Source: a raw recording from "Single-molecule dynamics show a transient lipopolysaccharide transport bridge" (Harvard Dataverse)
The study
The authors image single dye-labelled subunits (LptA, B, C, D or E) of the machine that carries LPS from the inner to the outer membrane, in bacteria inferred to be live Escherichia coli.

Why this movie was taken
It is one of several recordings of labelled LptA, made for tracking, in cells with arabinose-inducible LptC(G153R), a mutant with disrupted binding to LptA. Here it is induced (concentration unknown); other movies are uninduced controls. Yellow to white: LptA (tag and dye unknown). Blue: cell bodies from one inverted phase-contrast still taken about 22 s earlier and repeated in every frame, so it cannot show change and may be offset. TIRF lights only the side of each cell next to the coverslip. 150 frames, 0.10 s apart, 0 to 15.2 s of a 41 s recording; no stimulus recorded during the movie. The crop is 30.7 µm wide (0.080 µm per pixel), smoothed, background-subtracted, with fixed contrast that saturates the brightest objects and no bleach or drift correction. Spots can vanish by bleaching, blinking or leaving the lit zone; some may be dye on the glass. Brightness and spot counts cannot be compared between movies.

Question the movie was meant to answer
How do LptA molecules move in cells where LptC(G153R) is induced, compared with uninduced controls?

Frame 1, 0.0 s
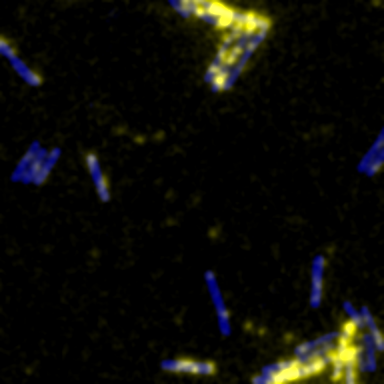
These rod-shaped cells, inferred to be *E. coli*, must move newly made LPS from the inner membrane across the aqueous periplasm to the outer membrane. From other work, the transporter LptB2FG uses ATP to extract LPS and push it through LptC onto LptA, whose joined β-jellyroll folds form a bridge to LptD-LptE in the outer membrane. LptC(G153R) binds LptA poorly, so inducing it probes whether the inner-membrane attachment restrains LptA. LptA in a complete bridge should be nearly immobile. Released LptA could diffuse through the periplasm, perhaps fast enough to blur within one 0.1 s frame, or stay slow if still held by LptD. Whether native LptC is also present is not stated.

At this moment LptA signal differs greatly between cells: two clusters are crowded and partly saturated, while most isolated cells carry only faint signal, such as the cell in the close-up, with some at one pole and along one flank. Uneven labelling, bleaching or different contact with the lit zone could explain this as well as LptA abundance. Faint spots lying away from any cell are probably dye on the glass, and could mimic immobile LptA. A single frame cannot show whether any molecule is bridged or free.

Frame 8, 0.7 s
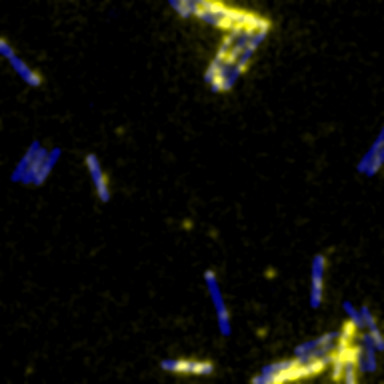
Some LptA stays in place for the whole 0.7 s, as expected if it is held in the envelope. In the long isolated cell, one faint spot about a third of the way from a pole keeps its position throughout. A freely diffusing periplasmic protein would probably cross a micron or more in that time, so this LptA, if truly in the cell, is probably tethered: at LptD, or in a bridge that survives because LptC(G153R) binding is weakened rather than lost, or because native LptC is present. At that cell's opposite pole, signal brightens at about 0.5 s and then persists. No spot is seen travelling there, so arrival, blinking on and entry into the lit zone all remain possible.

Spots away from cells also hold still, then vanish or appear abruptly, including two new ones late in the interval. This fits dye blinking, bleaching or landing on the glass, so immobility alone does not prove bridging. In the crowded clusters, shifting brightness cannot be assigned to individual LptA molecules.

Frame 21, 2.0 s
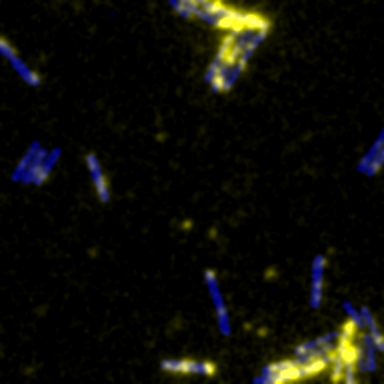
LptA signal seems to behave in two ways: some holds its place for about 2 s, while some rearranges within a few tenths of a second. In the long isolated cell, the spot a third of the way from one pole and the signal at the opposite pole both keep their positions. The first flickers, brightest near 1.6 s, and is weaker but still lit at 2.0 s. This extends the evidence that some LptA is tethered, probably at LptD or in surviving bridges.

In the short, brightly labelled cell, the strongest LptA signal shifts back and forth between mid-cell and one pole, and ends at the pole. Several spots on the glass stay put throughout, so drift does not explain this. LptA moving through the periplasm, as expected if LptC(G153R) holds it poorly, is one reading. Several fixed molecules blinking independently would look similar, and no single path can be followed.

The flank signal of the lone cell beside the small dim group does not vanish but is less fixed: it lies near mid-cell at 0.9 s and about 0.6 to 0.8 µm closer to one pole by 1.6 to 1.7 s. Loosely held LptA or neighbouring molecules lighting in turn would both explain this.

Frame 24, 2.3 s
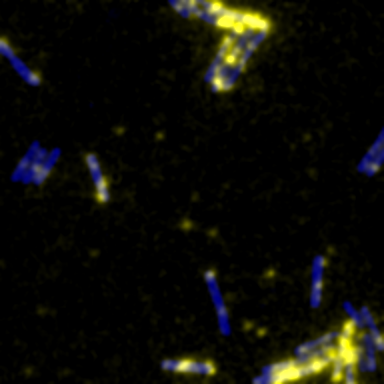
LptA signal builds up at one end of the lone cell beside the small dim group. It is spread faintly along the lower half at 2.0 s and gathers about two-thirds of the way along at 2.1 s. By 2.2 s there is also signal at the pole, about 1 µm away, and both remain at 2.3 s. A freely diffusing periplasmic protein could plausibly cover that distance in 0.1 s, so LptA released from weakened LptC(G153R) may have arrived and paused there. Because the flank signal stays, however, the pole probably shows a second molecule, which may simply have blinked on or entered the lit zone.

In the short bright cell, mid-cell regains strength as the pole dims. LptA brightness alternating between the same two places now favours molecules held at separate sites over one shuttling population.

The long cell's polar LptA stays put, and its second site also remains lit, consistent with tethering.

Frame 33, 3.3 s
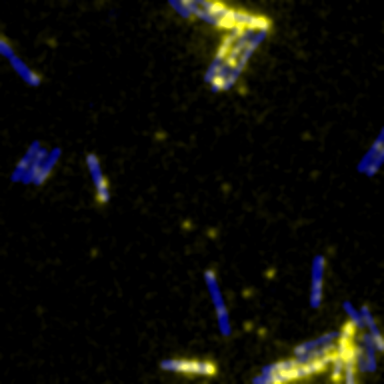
LptA in the lone cell beside the dim group now looks mostly held rather than freely moving. Its flank and polar signals both last the whole second, though their relative strength varies. A single molecule exploring the periplasm would not be expected to occupy both sites this long, so this strengthens the two-molecule reading. Each is probably held at LptD or in a bridge that survives weakened LptC(G153R) binding.

The short bright cell is less settled. Its LptA is strongest at mid-cell at 2.7 s, spreads through the stretch toward the pole by 2.9 to 3.0 s, and is strongest at the pole by 3.1 to 3.3 s. That intermediate signal weakens my earlier preference for just two fixed sites: mobile LptA, or several fixed molecules blinking along the cell, would fit better.

The long cell's polar LptA persists. In the upper cluster, polar LptA in the lower part also stays put while signal nearby flickers, but crowding prevents tracking of single molecules.

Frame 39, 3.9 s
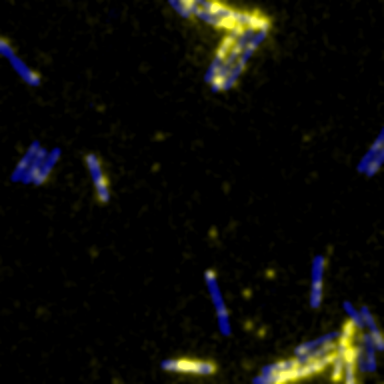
LptA in the lone cell beside the dim group behaves as two independent populations. The polar signal flickers, low at 3.7 and again at 3.9 s but recovering in between, while the flank signal about 1 µm away holds steady. That supports separate molecules, the flank one probably still tethered at LptD or in a surviving bridge. Recovery within 0.1 s makes a blinking dye likelier than bleaching or loss of the polar LptA. Signal at the opposite end rises briefly near 3.5 s and falls back, so it shows no lasting move.

In the short bright cell, LptA signal swings back from the pole to mid-cell by 3.7 to 3.9 s. Free diffusion of many molecules would even out along the periplasm rather than re-concentrate, so a few mobile LptA that pause at binding sites, or fixed molecules blinking, are likelier.

The long cell's polar LptA and the polar spot in the upper cluster persist, while spots on the glass vanish or appear abruptly, so blinking or bleaching remains a serious alternative.

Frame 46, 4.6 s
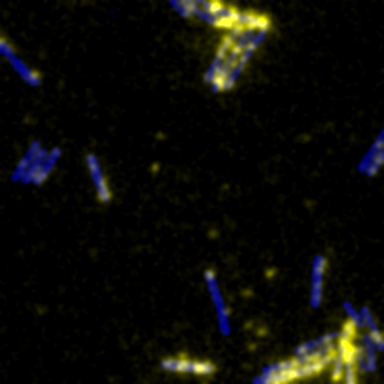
LptA appears to move in the short isolated cell beside the lower cluster, the clearest sign so far of a molecule that is not fixed. A compact spot shows at about 1.1 µm along the cell at 4.3 to 4.4 s and then lies at 0.9 µm and 0.7 µm in the next two frames, heading for the pole where another LptA signal already sits. The two spots farther along this cell stay lit and in place, so neither is the source. LptA loosened by weak LptC(G153R) binding would be expected to do this, although the spot may have entered the lit zone or lit up just before.

In the lone cell beside the dim group, flank LptA dims by roughly a third from 4.0 to 4.6 s but stays visible beside the pole, so its tether need not have been lost. Polar signal recovered at 4.0 s while the flank was still bright, favouring blinking or exchange over transfer between them.

In the short bright cell, mid-cell LptA gives way to a compact focus nearer one pole by 4.4 to 4.6 s. Redistribution of mobile LptA or unsynchronised blinking would both fit.

Polar LptA persists in the long cell, now for about 4 s, and in the upper cluster, supporting a long-held fraction.

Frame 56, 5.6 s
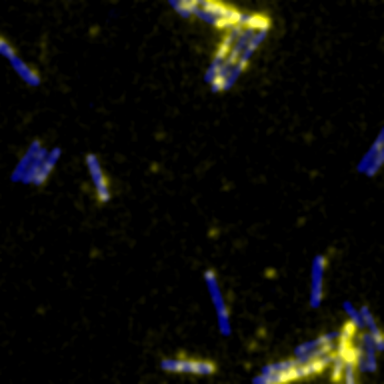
LptA reaches the pole of the short isolated cell and stays. The spot that was 0.7 µm along the cell at 4.6 s is at about 0.5 µm at 4.7 s and merges with the polar signal by 4.8 s. The pole then becomes nearly twice as bright as before and remains so to 5.6 s, as expected if a second LptA joined one already there. The journey, about 0.8 µm in 0.4 s, passes through intermediate positions, which fixed molecules blinking in turn would have to mimic in order. Capture at LptD, in a surviving bridge or simply crowding at the pole could stop it; the frames do not identify the partner.

In the lone cell beside the dim group, flank LptA brightens modestly from 4.7 s at the same place and lasts to 5.6 s, beside a flickering pole, so both sites probably hold LptA.

In the short bright cell, LptA signal is strongest around mid-cell from 4.8 to 5.1 s, then weakens overall and shifts modestly toward one pole by 5.6 s. The loss fits bleaching or blinking better than redistribution alone.

Polar LptA persists in the long cell, now for about 5 s, and in the upper cluster, so a held fraction coexists with mobile LptA.

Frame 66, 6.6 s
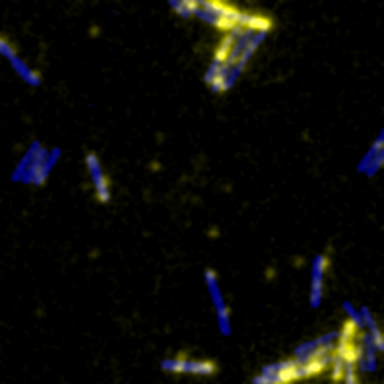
LptA in the lone cell beside the dim group still occupies both its flank and polar sites. The polar signal, weaker around 5.5 s, is strong again by 5.8 s, and both then last to 6.6 s with only modest flicker. Recovery at the same place points to LptA held at fixed sites, probably LptD or surviving bridges, with blinking dyes, although exchange of one LptA for another cannot be excluded.

The long cell adds a similar case: besides its lasting polar LptA, the site a third of the way from the opposite pole has stayed lit since the start and only brightens briefly at 6.3 to 6.5 s. Two LptA signals more than 3 µm apart, both fixed for over 6 s, are hard to reconcile with free diffusion.

The LptA that reached the pole of the short isolated cell remains: that pole keeps its raised brightness throughout, so capture there lasts well over a second.

In the short bright cell, LptA signal resolves by 6.6 s into a patch near mid-cell and a stronger one near one pole. Pausing mobile LptA and unsynchronised blinking both remain possible.

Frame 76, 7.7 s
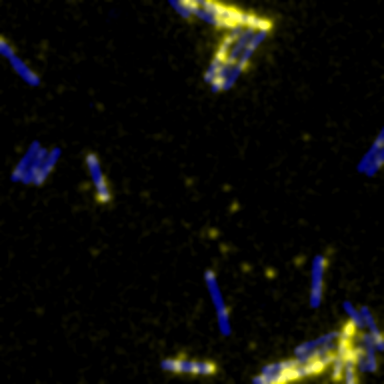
LptA in the upper cluster gives a fairly clear case of a held molecule. On the outer flank of the lower cells, a patch appears by 6.8 s and stays in place to 7.7 s, where signal had also been lit around 5.6 to 5.8 s, while the polar and opposite-flank LptA hold. Periplasmic LptA may have docked at LptD or a surviving bridge there, but no approach is seen, so a tethered molecule blinking on fits equally well. A patch between the flanks rises at 7.3 s and is only modestly weaker by 7.7 s.

In the lone cell beside the dim group, LptA signal at the end opposite the bright pole rises by about 6.8 s and holds to 7.7 s, without a matching loss elsewhere, while the flank flickers and the pole is strong from 7.3 s. Independent sites explain this best. The short bright cell keeps its polar LptA for this whole second, with separate patches along its length. This favours several holding sites over a single swinging population, without excluding mobile LptA.

Glass spots still appear and vanish, so disappearance cannot be read as release by LptC(G153R).

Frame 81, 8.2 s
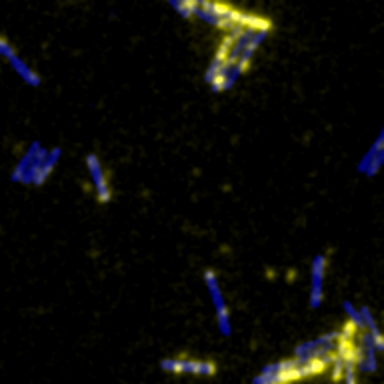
LptA continues to look mostly held in place in the cells whose signal can be resolved. In the long cell, its polar LptA and the site a third of the way from the other pole stay lit together for the full half second, so at least two molecules are probably tethered, at LptD or in surviving bridges. Polar and outer-flank LptA in the upper cluster also hold, and the flank patch is clearer by 8.0 s. The short bright cell keeps separate patches, while polar LptA in the lone cell beside the dim group dips near 8.0 s without clear relocation.

An apparent jump lies outside the cells. Beside the short isolated cell, one spot is replaced by another about 1.5 µm away by 8.1 s. Two spots are lit together at 7.8 to 8.0 s, so this is better explained by separate dyes on the glass going dark and lighting up than by one molecule hopping. The same handover inside a cell could be mistaken for fast LptA movement, so travel is convincing only when a spot passes through intermediate positions.

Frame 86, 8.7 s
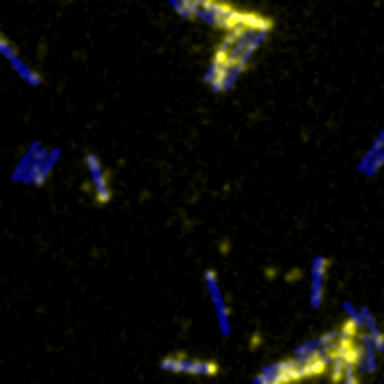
LptA near the pole of the short isolated cell loosens again. Where a molecule joined at 4.8 s, polar signal drops to nearer its earlier level, and by 8.5 to 8.7 s a separate compact patch sits 0.6 to 0.7 µm inside the pole. One LptA leaving its holding site and lingering nearby, as weak LptC(G153R) binding might allow, fits well; a second dye lighting up there cannot be excluded.

In the upper cluster, LptA redistributes without any clear sign of a molecule crossing the cells. The inner-flank patch of the lower cells, present from the start, is the brightest spot there by 8.6 to 8.7 s, while polar signal about 2 µm away weakens. The outer-flank patch, in place since 6.8 s, survives to 8.6 s and dims abruptly at 8.7 s as signal between the flanks, about 1 µm away, strengthens. A short move or independent blinking could explain this, and crowding prevents a choice.

In the short bright cell, polar LptA strengthens from 8.4 s as mid-cell signal fades, again fitting either mobile LptA pausing at the pole or independent blinking. Polar LptA persists in the long cell and strengthens again in the lone cell beside the dim group, supporting a held fraction. The long cell's other site has weakened by 8.7 s.

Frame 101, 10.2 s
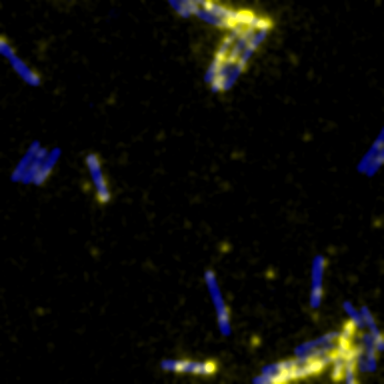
LptA in the upper cluster now looks better explained by separate holding sites than by transfer from pole to flank. In the lower cells, the pole is bright again by 9.0 s while the inner flank is still lit. The flank then dims at 9.4 s and recovers by 9.7 s, as expected for molecules that stay held while their dyes blink, although exchange would look similar.

In the long cell, polar LptA has dimmed gradually but is still in place, and the site a third of the way from the other pole fades until about 10.0 s. At 10.1 to 10.2 s a brighter spot switches on about 0.5 µm nearer that pole. It is therefore a neighbouring site, probably a different molecule lighting up, and there is no sign of LptA crossing the more than 3 µm from the bright pole.

In the short isolated cell, the patch inside the pole draws closer to it between 8.8 and 9.2 s and the two can no longer be separated reliably, as if LptA were returning to the same polar region.

Polar LptA in the short bright cell holds throughout, joined by a patch toward the opposite end, which again favours several holding sites.

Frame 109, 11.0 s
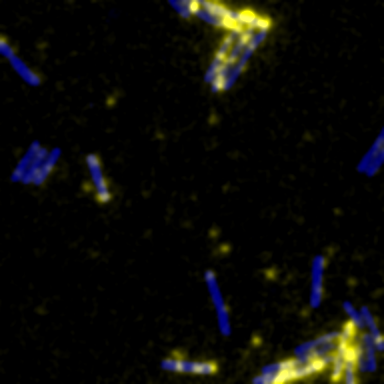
LptA in the long cell shows two sites behaving independently. The polar signal flares from about 10.4 to 10.7 s and then returns to its dimmer but steady level. The spot that lit near the other pole stays in place and bright until 10.9 s, through the whole flare, then switches off by 11.0 s, leaving faint signal at the older site beside it. LptA therefore did not cross between the two ends; the abrupt loss fits one dye bleaching or going dark, and the flare fits a second dye briefly lit at the pole.

In the short bright cell, polar LptA stays strong to about 10.8 s, then drops by 11.0 s without another site in the cell brightening to match. That fits blinking or bleaching better than simple redistribution. A patch appearing beside its other end by 10.7 s lies outside the cell outline, so it is probably on the glass.

Polar LptA persists in the lone cell beside the dim group. In the upper cluster's lower cells, it dims and recovers by 11.0 s, again pointing to a held fraction.

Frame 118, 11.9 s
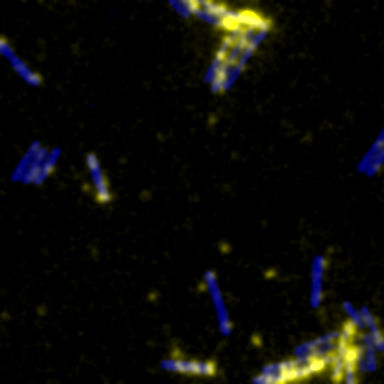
LptA in the upper cluster's lower cells again looks held at separate sites. The inner-flank LptA is bright by 11.2 to 11.3 s and stays put to 11.9 s. Signal near the lower pole sits at the tip until 11.3 s, is centred about 0.5 µm farther in by 11.4 s, and moves slightly farther still by 11.9 s. LptA loosened by weak LptC(G153R) binding could have made a short move and been recaptured. However, that inner position was also lit at 10.4 to 10.6 s, so neighbouring held molecules blinking out of step explain the shift at least as well in this crowded region.

The lone cell beside the dim group keeps its polar LptA throughout, extending the evidence for a held fraction. In the short bright cell, polar LptA recovers by about 11.4 s and remains strong to 11.8 s, so the weakening I noted at 11.0 s was not lasting. The long cell shows faint new signal at its far pole from about 11.7 s, too brief to call arrival. A spot on the glass fades by 11.4 s, showing that dye loss alone can mimic release.

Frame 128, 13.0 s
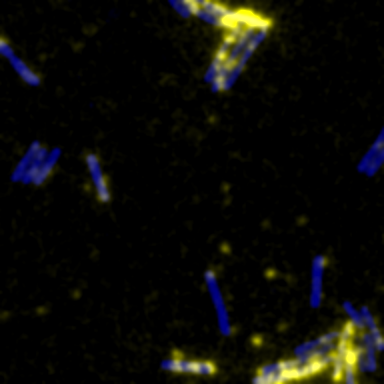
LptA appears to leave the pole of the short bright cell. Its polar patch, still at the tip at 12.1 s, lies about 0.3 µm inward at 12.2 s and 0.6 µm inward at 12.3 s, reaching roughly 1 µm by 12.6 to 13.0 s, while weaker polar signal is again visible from 12.4 s. Successive intermediate positions favour one LptA coming loose and drifting inward, as weak LptC(G153R) binding might allow, and another staying at the pole; in so bright a cell, neighbouring dyes lighting in turn remain possible.

The long cell's lasting polar LptA stays put to 13.0 s, although bleached or exchanged molecules could have been replaced at the same site. The faint signal at its far pole is largely gone by 12.1 s. Weak signal then persists just outside that pole; a slight offset of the cell outline could put it in the envelope, but dye on the glass is equally possible.

In the short isolated cell, signal at one pole's edge holds throughout while that near the other end fades by about 12.4 s, probably by blinking or bleaching. The lone cell beside the dim group loses signal at both ends by 13.0 s, while its flank stays faintly lit. One glass spot also goes dark by 12.8 s, so loss does not identify release.

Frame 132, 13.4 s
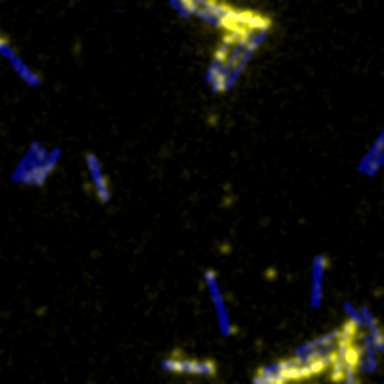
LptA in the resolvable cells mostly stays where it was over these 0.4 s, with no molecule seen travelling. The long cell's polar LptA and the edge signal at one pole of the short isolated cell both persist, consistent with molecules held at LptD or in surviving bridges, although the latter lies partly outside the cell outline and could be dye on the glass. In the lone cell beside the dim group, polar LptA brightens at 13.1 to 13.2 s and weakens by 13.4 s without a matching gain on the flank, which fits blinking at a held site better than transfer. The short bright cell's polar patch weakens as signal nearer its other end gains modestly, which either mobile LptA or unsynchronised blinking could produce.

The clearest change is on the glass: a bright, stationary spot dims at 13.2 s and is gone by 13.3 s. Dye loss or detachment can thus be this abrupt, so a similar loss inside a cell would not show release by LptC(G153R).

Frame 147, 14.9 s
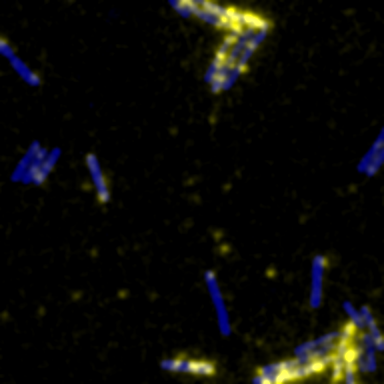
LptA travels within the short isolated cell, and here its path can be followed. A compact spot emerges near one end by 13.5 s, moves toward mid-cell, reaches it at 14.0 to 14.3 s and returns by 14.7 s, covering about 0.7 µm each way, while the cell's polar LptA and spots on the glass keep their places. Back-and-forth steps of 0.1 to 0.2 µm per frame suggest slow, wandering diffusion, roughly 0.1 to 0.2 µm²/s. That is too mobile for LptA fixed on LptD, since outer-membrane proteins are immobile in other work (PMC11912417), and probably too slow for a lone free periplasmic protein. Loose or repeated contact with partners after LptC(G153R) weakens the bridge is one guess.

Signal in the short bright cell also shifts about 0.5 µm along the cell toward the pole from 14.2 to 14.9 s, though crowding makes this less certain.

Other LptA stays held. The upper cluster's outer flank lights by 13.6 s and persists to 14.9 s with some dimming, centred about 0.3 µm from the patch seen there earlier, so it is probably a neighbouring site. Polar LptA in the lone cell beside the dim group dims and recovers, and in the long cell it persists; the signal outside that cell's far pole is gone by 14.1 s.

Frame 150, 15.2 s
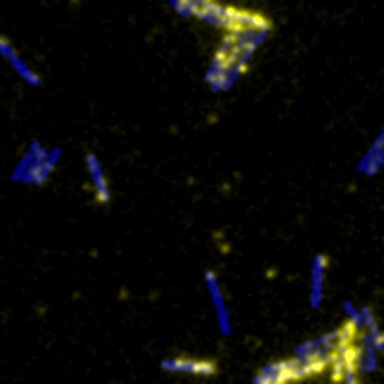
LptA stays mainly in place over these last 0.3 s. In the upper cluster's lower cells, the outer-flank LptA is still there and looks more compact from 15.0 s, now more than 1.5 s after it lit, which supports a held site at LptD or in a surviving bridge. Signal at the very tip of these cells fades by 15.0 s while LptA just inside it remains, so blinking or a short local shift could explain the loss.

Polar LptA in the lone cell beside the dim group peaks at 15.1 s, another flicker at a fixed site. In the short bright cell the inner patch edges about 0.25 µm farther toward the pole as the separate polar focus fades, and the long cell keeps its polar LptA.

Overall, a held LptA fraction probably persists despite LptC(G153R) induction, alongside LptA that can travel, seen most clearly in the short isolated cell. Rapidly diffusing LptA could be blurred into the background and missed, so whether the mutant increases release needs tracking against uninduced controls.

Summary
In *E. coli*, LptB2FG extracts LPS from the inner membrane and, from other work, passes it through LptC and a periplasmic LptA bridge to LptD-LptE. LptC(G153R) binds LptA poorly, so inducing it could weaken the inner-membrane end of this bridge.

Where cells could be resolved, much LptA signal stayed at fixed sites and flickered. The long isolated cell kept polar LptA from about 0.5 to 15.2 s and a second site, over 3 µm away, from 0 to about 8.5 s before it faded. In the lone cell beside the dim group, flank and pole were lit together from 2.3 s, each varying independently. Some LptA moved. In the short isolated cell a spot travelled about 0.8 µm to the pole between 4.4 and 4.8 s and nearly doubled the polar brightness. Another wandered about 0.7 µm toward mid-cell and back from 13.5 to 14.7 s. In the short bright cell, a polar patch appeared to drift about 1 µm inward from 12.1 to 12.6 s.

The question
This movie answers the question partly. Some LptA is apparently held for seconds despite induction, probably at LptD or in bridges that survive weakened or native LptC binding; the best support is the long cell's two fixed sites (0.5 to 8.5 s). Other LptA moves slowly within the cell, at roughly 0.1 to 0.2 µm²/s in the best path (13.5 to 14.6 s), while polar and glass spots stayed still. A rough comparison with other recordings points the same way: spot paths inside cell outlines that wandered more than 0.5 µm were 8 of 110 here, but 1 of 125 in two uninduced recordings, and 0 of 27 off cells here. Crowding in bright cells can fake such wandering, labelling differs between recordings, and few cells were sampled, so this suggests, but does not establish, more mobility with induction. Fast LptA may blur out within each 0.1 s frame, and blinking, exchange and dye on the glass complicate the held fraction.

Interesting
1. LptA reached the pole of the short isolated cell (4.8 s) and kept it bright for about 3 s; by 8.5 s a separate patch lay 0.6 to 0.7 µm inside it. This may be binding and release at one region, or coincident blinking. Confidence is moderate for arrival and low for release. Two-colour imaging with LptD, plus blinking measured in fixed cells, would separate these.

2. Lasting LptA sites are often polar (long, lone and short bright cells). In other work old porin accumulates at poles, but LptD appears as islands spread randomly over the outer membrane (PMC11912417), so LptD alone may not explain this. Confidence is low, as few cells are resolvable. Mapping LptA and LptD along many cells, with old poles marked, would test it.

3. LptA signal differs greatly between cells: two clusters stay bright while another touching group stays dim, so contact between cells alone does not explain it. Uneven labelling, expression or permeability could. Confidence is high for the difference and low for its cause. Imaging total LptA with a fluorescent-protein fusion, alongside LptC(G153R) levels and a dye-only control, would test this.

